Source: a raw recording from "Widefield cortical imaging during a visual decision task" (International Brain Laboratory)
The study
Head-fixed mice turn a wheel to report which side a visual grating is on, while calcium-dependent fluorescence is imaged live across the dorsal cortex in widefield. Gratings vary in contrast, including 0%.

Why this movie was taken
It is one excerpt of many from several mice and days, collected to record cortical activity during the task; it was not chosen for what it shows and may be uneventful. Left panel: fluorescence under 470 nm light. Right panel: change from the excerpt's own mean (mid-grey none, white +6%, black -6%), not corrected for blood flow, so brightness changes need not be neural. One contrast is used for the whole movie. 417 frames, 0 to 40.0 s (about 0.1 s apart). Scale, orientation, mouse line and indicator are not given. Grating onsets (L left, R right): 0.6 s L 100%; 3.7 R 12.5%; 7.5 L 12.5%; 10.8 R 12.5%; 14.1 L 25%; 17.3 R 25%; 21.0 L 25%; 24.1 L 12.5%; 28.0 R 100%; 31.3 R 0%; 35.4 L 25%; 39.3 L 6.25%. Outcomes came 0.3-1.1 s after onset: errors at 24.4 and 31.7 s, reward on all other trials.

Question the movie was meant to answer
Does fluorescence across the dorsal cortex change around gratings, wheel responses and outcomes, and if so where and when, and does it differ with side, contrast or outcome?

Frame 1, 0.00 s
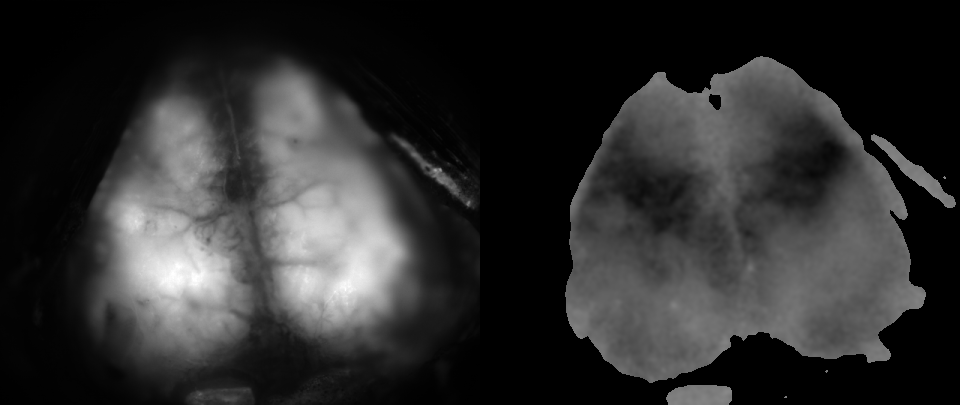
The two hemispheres of a mouse's dorsal cortex lie side by side, separated by the dark midline sinus, with branching surface vessels that absorb the excitation and emitted light. If the narrow end is frontal, as the outline suggests, motor areas lie there, somatosensory cortex behind and lateral to them, and visual and retrosplenial cortex toward the broad end. Spiking and synaptic input raise calcium in neurons, and an indicator, probably of the GCaMP type, converts that into fluorescence summed over thousands of cells and their processes. A grating should first drive visual cortex opposite its side; turning the wheel and licking for reward normally engage motor and somatosensory cortex in both hemispheres. The trials test whether side, contrast and outcome shape these patterns.

Now, 0.6 s before a full-contrast left grating, the cortex is already unevenly active. Fluorescence is well below the excerpt's mean in a roughly symmetrical pair of fronto-lateral patches, probably sensorimotor cortex, while posterior cortex sits only slightly below mean. The paired dip would fit a mouse holding the wheel still before the stimulus, though the wheel is not shown. Increased blood volume could also darken these regions, and the brightness of the raw image reflects indicator level and optics as much as activity.

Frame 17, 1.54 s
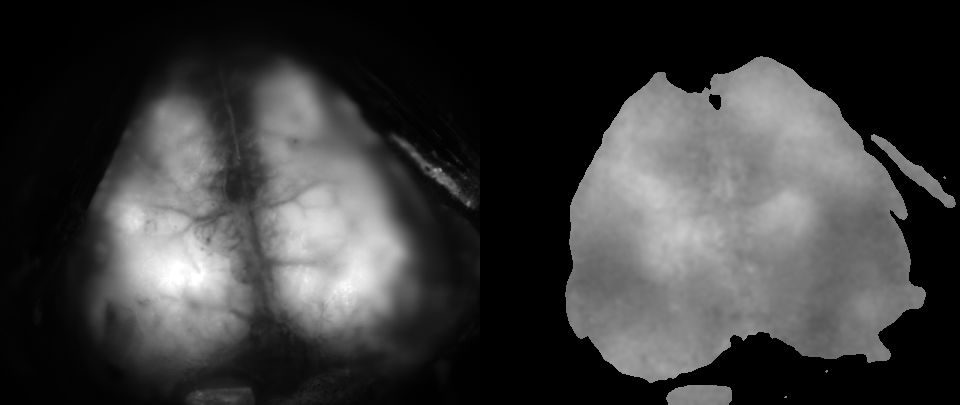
Sensorimotor cortex swings from low to high activity as the mouse goes through its first trial. The paired dip is deepest at about 0.2 s and is already lifting fronto-laterally before the left grating appears at 0.6 s, so the grating did not start the recovery. By 1.54 s, half a second after the reward at 1.0 s, bilateral medial patches rise above the mean, probably limb somatosensory and neighbouring motor or parietal cortex. The symmetry and timing fit wheel turning or licking, though neither is visible.

A weak posterolateral patch is bright by 1.06 s, more clearly in the hemisphere on the right. Visual cortex could be answering the left grating, if the image is not mirrored, but both sides were rising from about 0.4 s, before onset, so a stimulus response cannot be separated from that recovery.

The midline sinus begins to brighten at 0.87 s, before the reward, saturates by 1.25 s and is gone by 1.54 s. A venous sinus holds no neurons, and its side branches brighten slightly too, so it probably lost absorbing blood briefly, perhaps as a body movement changed intracranial pressure. The absence of a dark partner edge argues against a simple sideways brain shift.

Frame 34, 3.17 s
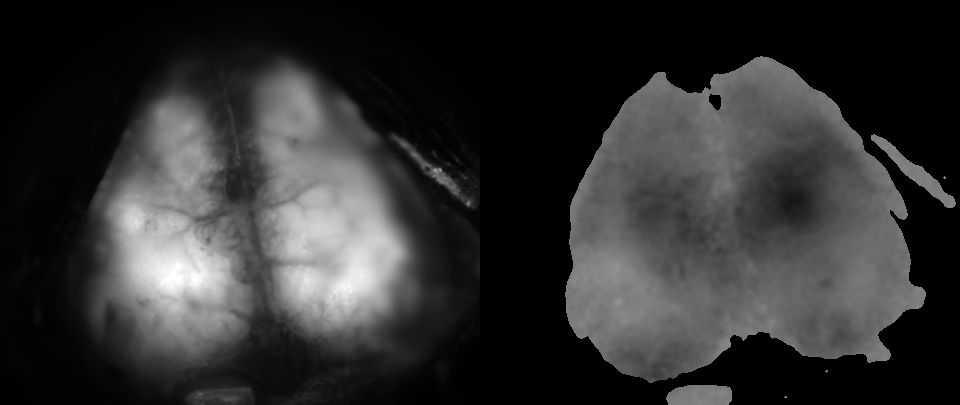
Sensorimotor cortex completes another active-to-quiet swing after the first reward, which came by 1.7 s. The paired medial patches, probably limb somatosensory and adjoining motor cortex, brighten strongly at 1.83 and 2.12 s, fade by 2.31 s and are near the mean by 2.60 s. Licking or a body movement is the likely driver. The midline sinus flares again at 1.83 s, extending along side branches, so part of that brightening is vascular. The patches outlast the flare, which favours neural calcium for the remainder, although vessel-like streaks persist in one of them.

A dip then begins fronto-laterally in the hemisphere on the right and by 3.17 s is centred where that side's bright patch was, with a weaker partner across the midline. It could be sensorimotor quieting as the mouse holds still before the 3.7 s grating, as before the first trial. Arterioles dilating about a second after activity would also darken the same tissue; without blood-flow correction, both may contribute.

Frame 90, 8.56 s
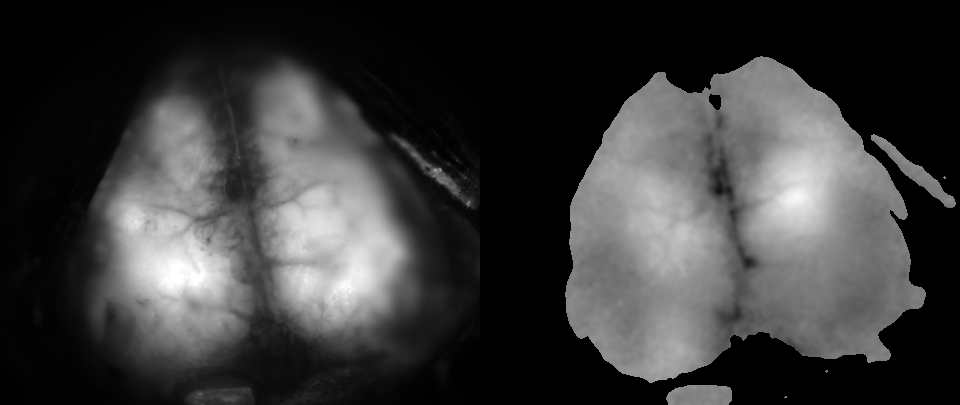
Visual cortex becomes active before sensorimotor cortex on the second trial. Posterolateral cortex on both sides rises from 3.75 s, just after the right grating at 3.7 s, and peaks at 4.62 s, about 5% above the mean in the hemisphere on the left and 4% in the other. The sinus stays near or below its mean for most of that climb, which favours neural calcium. The slight bias suits a visual response, if the image is not mirrored, but the rise is slow and bilateral, so arousal or movement could add to it.

Sensorimotor cortex follows, first in the hemisphere on the left by 4.4-4.6 s, before the reward at 4.8 s. Both medial patches are saturated at 5.29 s and near the mean by 6.15 s, when a lateral focus, possibly whisker or face cortex, is bright in the hemisphere on the right.

Paired dips follow by 6.92 s and deepen until the left grating, fitting wheel holding or delayed blood inflow, while posterior cortex already brightens. From 7.79 s, around the reward at 7.9 s, the sinus swings repeatedly between bright and dark as sensorimotor activity builds, more in the hemisphere on the right. At 8.56 s the sinus is dark but the patches are bright, which favours neural calcium.

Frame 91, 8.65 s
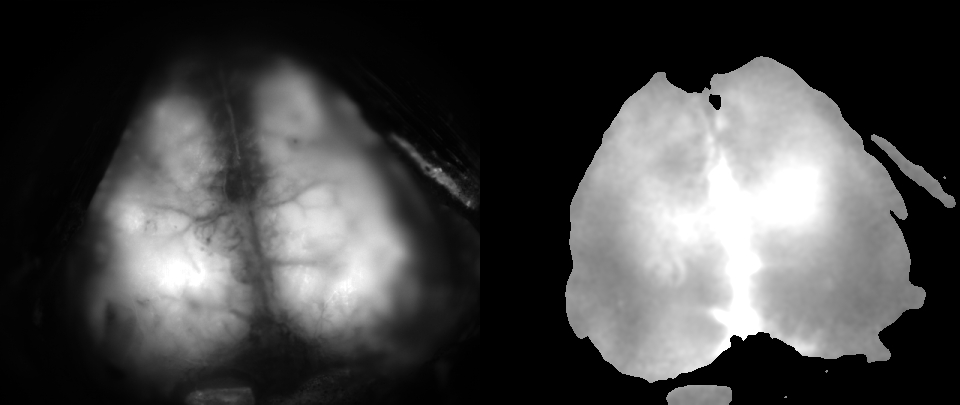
The midline sinus has probably emptied abruptly on top of a sensorimotor activation that was already under way. Within one 0.1 s step the sinus goes from darker than the mean to saturated along most of its length, together with its posterior branch, repeating the bright-dark alternation seen since 7.8 s. Arteriole dilation takes around a second, so a mechanical cause fits better, such as a body movement squeezing venous blood out or shifting the brain in depth.

The patch in the hemisphere on the right, bright before this flare, now saturates too, and its partner across the midline rises less. Neural calcium probably supports the asymmetry, but the extra brightening cannot be separated from blood loss: most of the cortex lightens slightly and a curved, vessel-like streak appears in the other hemisphere. The reward came at 7.9 s, so licking or a postural shift could drive both, though neither is visible.

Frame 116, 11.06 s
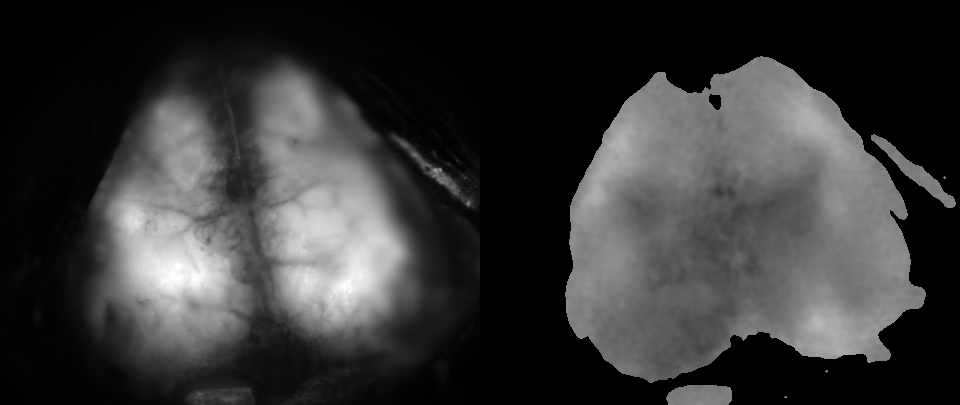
Sensorimotor cortex drops from its post-reward peak into a quiet phase, then only partly recovers as the fourth trial starts. At 9.04 s the sinus flare is narrowing while the patch in the hemisphere on the right stays saturated and rounded, which supports a neural contribution there. Both patches are close to the mean by 9.42 s. Paired dips follow, deepest around 9.8-10.3 s; the fronto-lateral parts then lift, but the medial areas are still about 3% below the mean when the right grating appears at 10.8 s. Delayed blood inflow could contribute, but at 9.81 s the dip is deeper in the hemisphere whose activation was weaker, so inflow scaled to prior activity is not a full explanation; quieting while the wheel is held still probably contributes. Paired frontal medial patches, perhaps secondary motor cortex, stand out from the dip around 10.2-10.4 s.

A posterolateral patch, probably visual cortex, brightens by 10.67 s in the hemisphere on the right, before the grating, so this grating cannot have caused it, and it fades afterwards. By 11.06 s both fronto-lateral margins brighten, before any outcome, perhaps with movement preparation or whisking.

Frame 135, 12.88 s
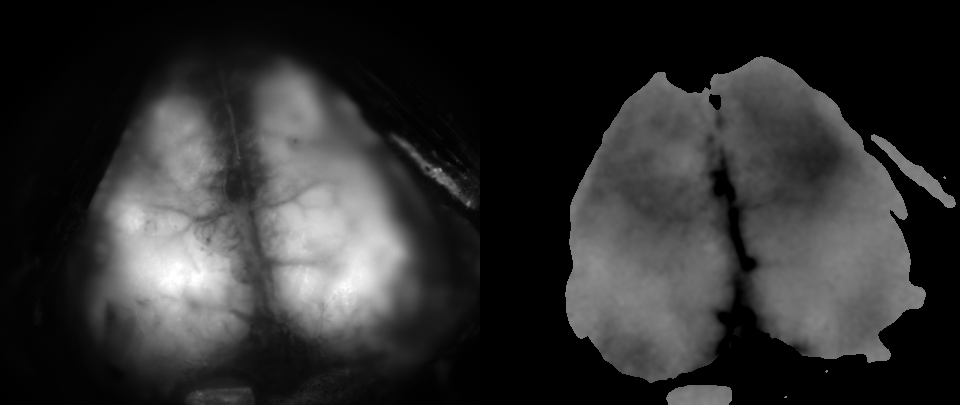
Sensorimotor cortex goes through another active-to-quiet cycle around the fourth response and reward, which came between 11.1 and 11.9 s. Activity rises fronto-laterally in both hemispheres by 11.35 s and peaks at 11.63 s in a saturated focus in the hemisphere on the right. As the focus fades, activity lingers more medially on both sides through 12.31 s. The same hemisphere dominated after the left grating at 7.5 s, so the asymmetry does not simply follow grating side; a preferred paw or posture might explain it. No distinct visual response appears opposite the grating.

The midline sinus flares with this activation, then turns dark by 12.31 s while the patches are still bright, so the later patch signal is probably neural. It stays strongly dark at 12.60 and 12.88 s, probably congested with blood or displaced in depth, so its dark phase is not always a rapid swing.

By 12.88 s paired dips return, deepest where the focus peaked 1.25 s earlier. That fits delayed blood inflow, though quieting could contribute.

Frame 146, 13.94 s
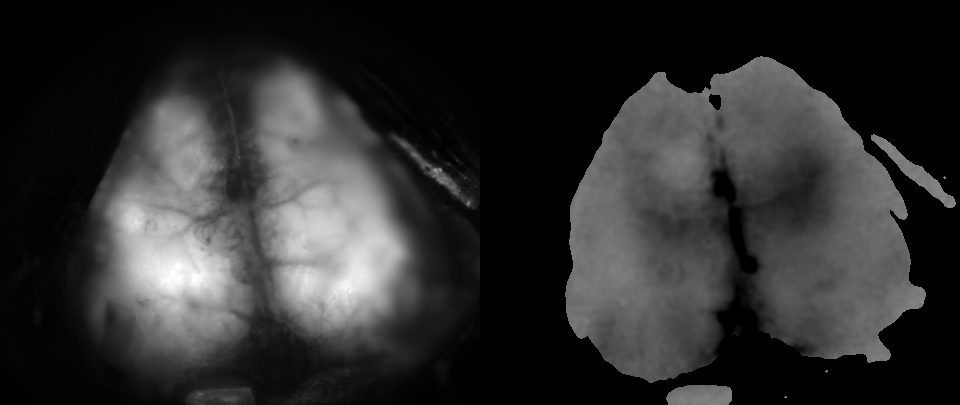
Sensorimotor cortex stays in its post-reward dip, while a more frontal medial area becomes briefly active before the left grating at 14.1 s. The dip is deepest fronto-laterally at 13.08 s, then shifts medially and backward, still strongest in the hemisphere on the right at 13.94 s. Activity took a similar lateral-to-medial path between 11.63 and 12.31 s, so the dip seems to follow it by roughly 1.5 s. That strengthens the case for delayed blood inflow, though quieting moving across the same areas is also possible.

Paired frontal patches, probably secondary motor cortex, emerge by 13.27 s, clearer in the hemisphere on the left, and fade by 13.94 s. They precede the grating, so anticipation or small movements are possible causes. Lateral cortex of the same hemisphere, ahead of visual cortex and perhaps in whisker areas, also brightens around 13.1-13.6 s, while visual cortex stays at or below its mean.

The sinus remains dark, thinning by 13.46 s and widening at 13.75 s as the cortex darkens broadly, which suggests a shared vascular or mechanical change.

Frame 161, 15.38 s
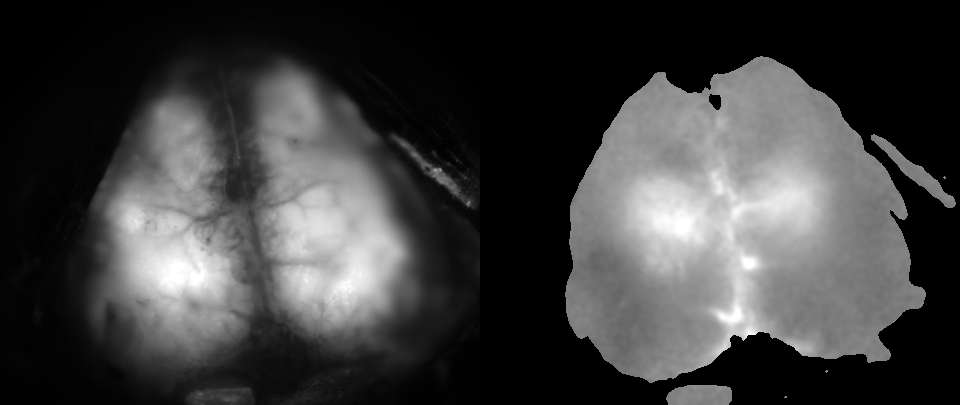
Sensorimotor cortex moves from its dip into a strong bilateral activation during the fifth trial. The paired dips persist through 14.42 s. Fronto-lateral cortex brightens at 14.62 s, at the time of the reward and more in the hemisphere on the right, and by 14.90 s both medial patches are active. Wheel turning or licking could drive them. At 15.38 s the patch in the hemisphere on the left has the brighter core, so the other hemisphere does not always dominate, even after left gratings.

The sinus swings from dark to saturated by 14.62 s, to widely dark at 15.19 s, then bright again at 15.38 s. Such fast reversals favour movement or pressure changes. The patches stay bright through both phases, which supports neural calcium.

Posterolateral cortex climbs from about 1.5% below the mean at 13.94 s to 3% above it at 14.62 s in the hemisphere on the right, opposite the left grating if the image is not mirrored. A visual response could be part of this, but the climb began before the grating at 14.1 s, the other side rose with it to nearly 2%, and the sinus flare overlaps the end, so it remains tentative.

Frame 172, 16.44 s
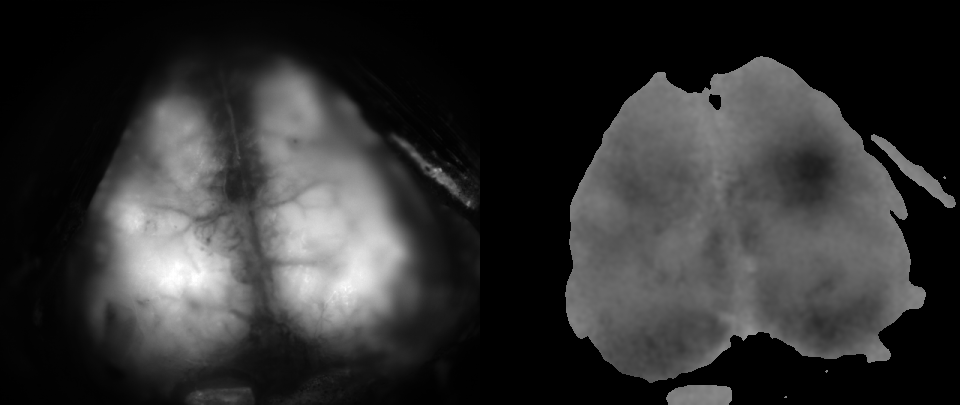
Sensorimotor cortex holds its post-reward activation for about half a second, then switches off within roughly 0.4 s. Both medial patches are strong from 15.58 to 15.96 s, the one in the hemisphere on the left more intense and longer lasting. The sinus stays bright, though narrower, through this whole plateau and returns to its mean only at 16.06 s, so blood displacement may add to the peak. The patches outlast it by 0.1-0.2 s, and they were bright during the earlier dark phase at 15.19 s, so part of the signal is probably neural. Continued licking could sustain it.

By 16.25 s both patches are near the mean, and by 16.44 s a dip is centred fronto-laterally in the hemisphere on the right, with a weak partner. It lies ahead of that side's late patch, where activity began at 14.62 s, so blood inflow delayed by about 1.8 s could explain the place. However, most of the dip appears within 0.2 s, fast for dilation alone, so falling neural activity or the accompanying cortex-wide darkening probably adds to it.

Posterolateral cortex, probably visual, also dims on both sides, 0.9 s before the next grating.

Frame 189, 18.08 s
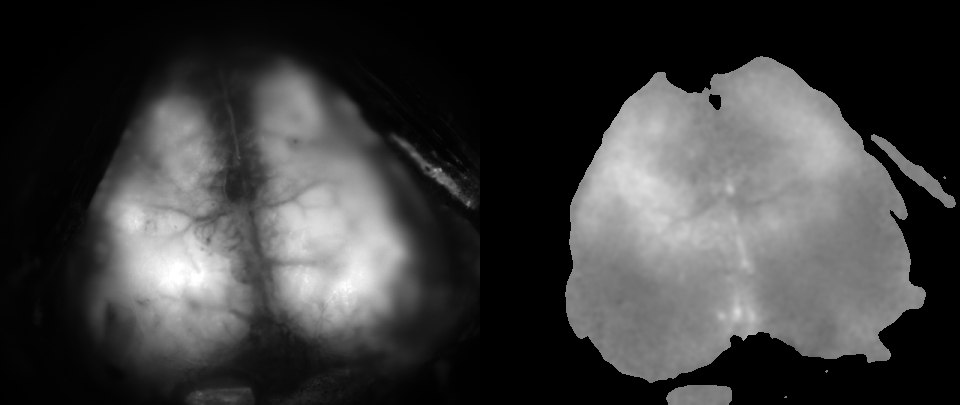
Sensorimotor cortex reaches the bottom of its dip before the right grating, then becomes active again during the sixth trial. The paired dips are deepest around 17.02 s and already lifting by 17.31 s, so the grating at 17.3 s did not start the recovery. The dip is deeper in the hemisphere on the right although the other had the stronger activation, so blood inflow scaled to that activity again falls short; quieting before the stimulus probably contributes. Posterior cortex also recovers by 17.31 s.

A faint posterolateral patch brightens at 17.50 s in the hemisphere on the right, the same side as after left gratings, which further weakens a side-specific visual reading.

The sinus saturates at 17.79 s while medial sensorimotor cortex is still dim, and has mostly faded by 18.08 s. Fronto-lateral cortex is then active on both sides, more in the hemisphere on the left, where activity extends medially. Side branches stay dark across this tissue, favouring neural calcium over blood loss. Wheel turning or licking could drive it.

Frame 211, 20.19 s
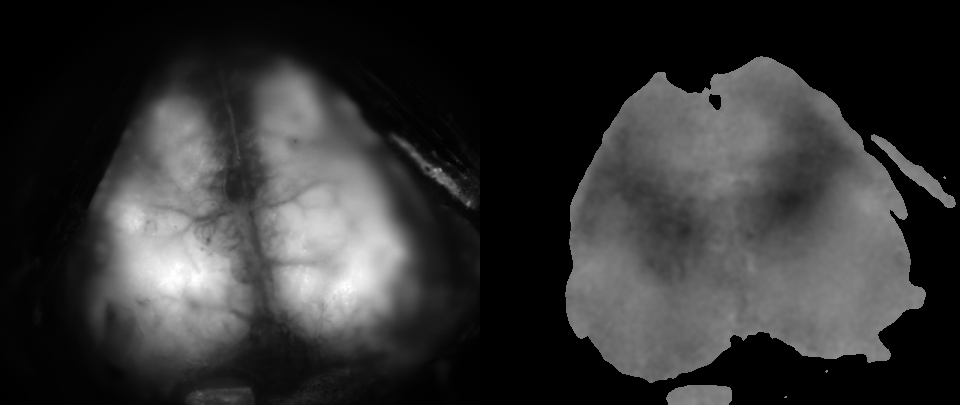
Sensorimotor cortex carries its activation from fronto-lateral to medial areas around the sixth reward, which came between 17.6 and 18.4 s, then falls into another dip. By 18.46 s both medial patches are bright while the frontal sinus is dark, which favours neural calcium, perhaps from licking or paw movement. The sinus saturates at 18.75 s and is near the mean by 19.13 s, probably a movement-related pressure change. The patches outlast it, now stronger in the hemisphere on the right, although curved vessel-like streaks in the other show that part of that signal is vascular. Both are near the mean by 19.52 s.

The dip is fronto-lateral at 19.81 s and more medial by 20.19 s, repeating the path of activity about 1.7 s later. It is first deeper in the hemisphere on the left, where early activity was stronger, and then darkest where the late focus peaked. Unlike the dips at 9.8 and 17.0 s, this fits blood inflow scaled to activity, though quieting could contribute.

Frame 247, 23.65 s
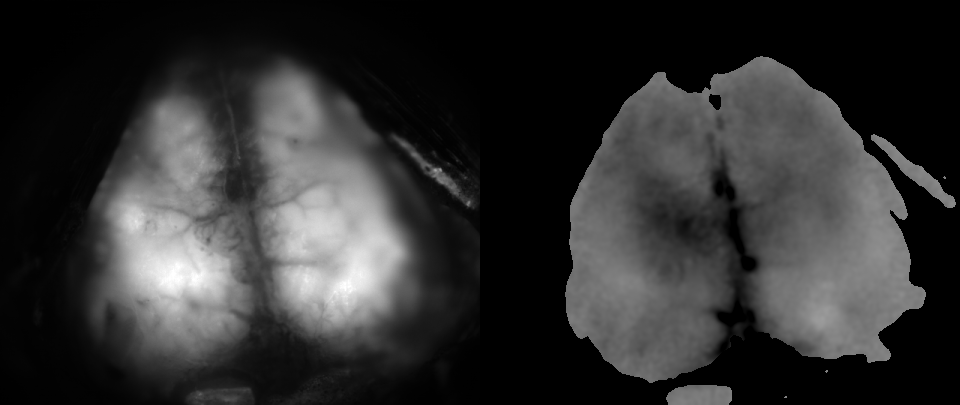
Sensorimotor cortex goes through a seventh active-to-quiet cycle, while posterolateral, probably visual, cortex swings on its own from a dip to activity. The old paired dips linger at 20.77 s and have mostly lifted by 21.35 s. By then, 0.35 s after the left grating, visual cortex is 2-3.5% below the mean on both sides, more so in the hemisphere on the left. It was already this dim at 20.96 s, before the grating, so the dip is not a stimulus response; falling spontaneous activity or blood inflow is plausible.

Around the reward at 21.5 s the sinus flares, and by 21.92 s fronto-lateral cortex is active bilaterally, with a medial focus in the hemisphere on the right. Dark side branches beside it favour neural calcium. Little remains by 22.60 s.

Visual cortex then brightens on both sides at 22.8-22.9 s, more in the hemisphere on the left, where it reaches nearly 4%. The sinus is near its mean and no grating appears, so spontaneous activity or arousal is likely.

From 23.08 s the sinus is strongly dark, probably congested or displaced. The new dip deepens mainly in the hemisphere on the left, opposite the brighter focus, so inflow scaled to activity again fits poorly; quieting may contribute.

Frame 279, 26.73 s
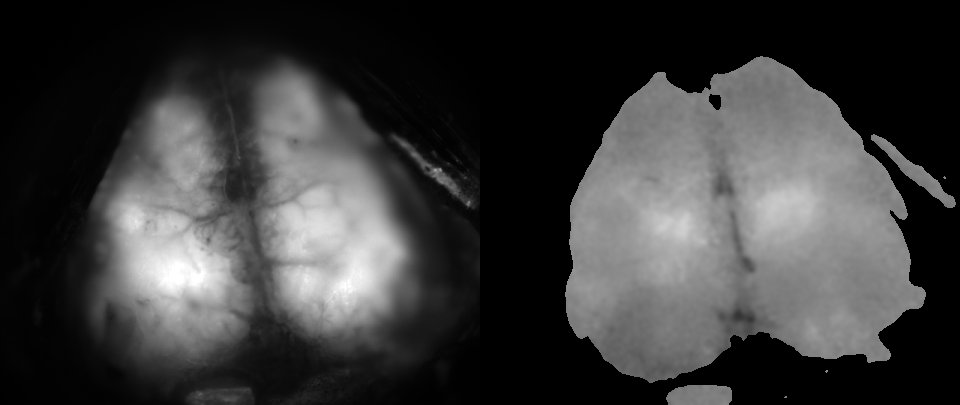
Sensorimotor cortex activates briefly around the first error (24.4 s), but the later medial phase seen after most rewards does not follow promptly. Fronto-lateral cortex is active on both sides at 24.71 s, probably with wheel turning. By 25.19 s it is near or below the mean, which would fit absent reward licking, although the seventh rewarded trial also faded early and this is a single error.

Posterolateral, probably visual, cortex is already bright in the hemisphere on the left at 24.13 s, too soon for the 24.1 s grating. Patches on both sides at 24.71 s could include a visual response. Both areas dip by 25.67 s, fitting delayed blood inflow or falling activity.

A lateral focus, possibly whisker cortex, stands out in the hemisphere on the right at 25.67 s. The sinus darkens and widens through 26.25 s as paired sensorimotor dips return. By 26.73 s the sinus has largely recovered and both medial patches are active, without a new grating or reward. Spontaneous movement is therefore a likely driver, and these patches are not reward-specific.

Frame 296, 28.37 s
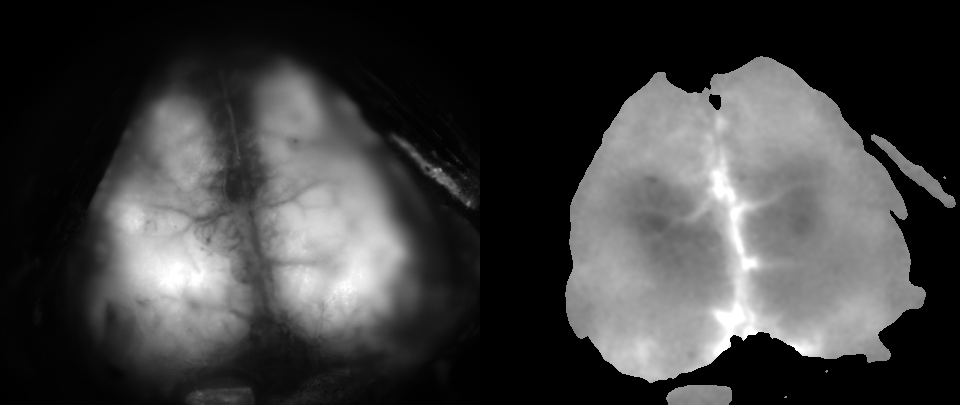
Sensorimotor cortex finishes its spontaneous activation and falls into a dip, where it remains as the full-contrast right grating appears at 28.0 s. Both medial patches peak at 26.83 s together with a one-frame sinus flare, so a brief body movement probably accompanies them. At 26.92 s the flare is gone but about four fifths of the patch signal remains, which supports neural calcium; they are nearly gone by 27.31 s. A dip starts fronto-laterally in the hemisphere on the left at 27.50 s and is paired by 27.79 s, deepening through 28.27 s. It partly overlaps the former patches about 1 s after their peak, so delayed blood inflow is plausible, though quieting before the grating fits too.

Visual cortex now shows a plausible stimulus response. Posterolateral cortex in the hemisphere on the left, opposite the grating if the image is not mirrored, sits near its mean at 28.08 s and gains about 1.5% by 28.27 s, three times the gain on the other side, while the sinus is still dark. One trial cannot exclude a spontaneous rise. By 28.37 s the sinus and its branches flare, probably with wheel movement, and most cortex lightens while the dips persist beneath.

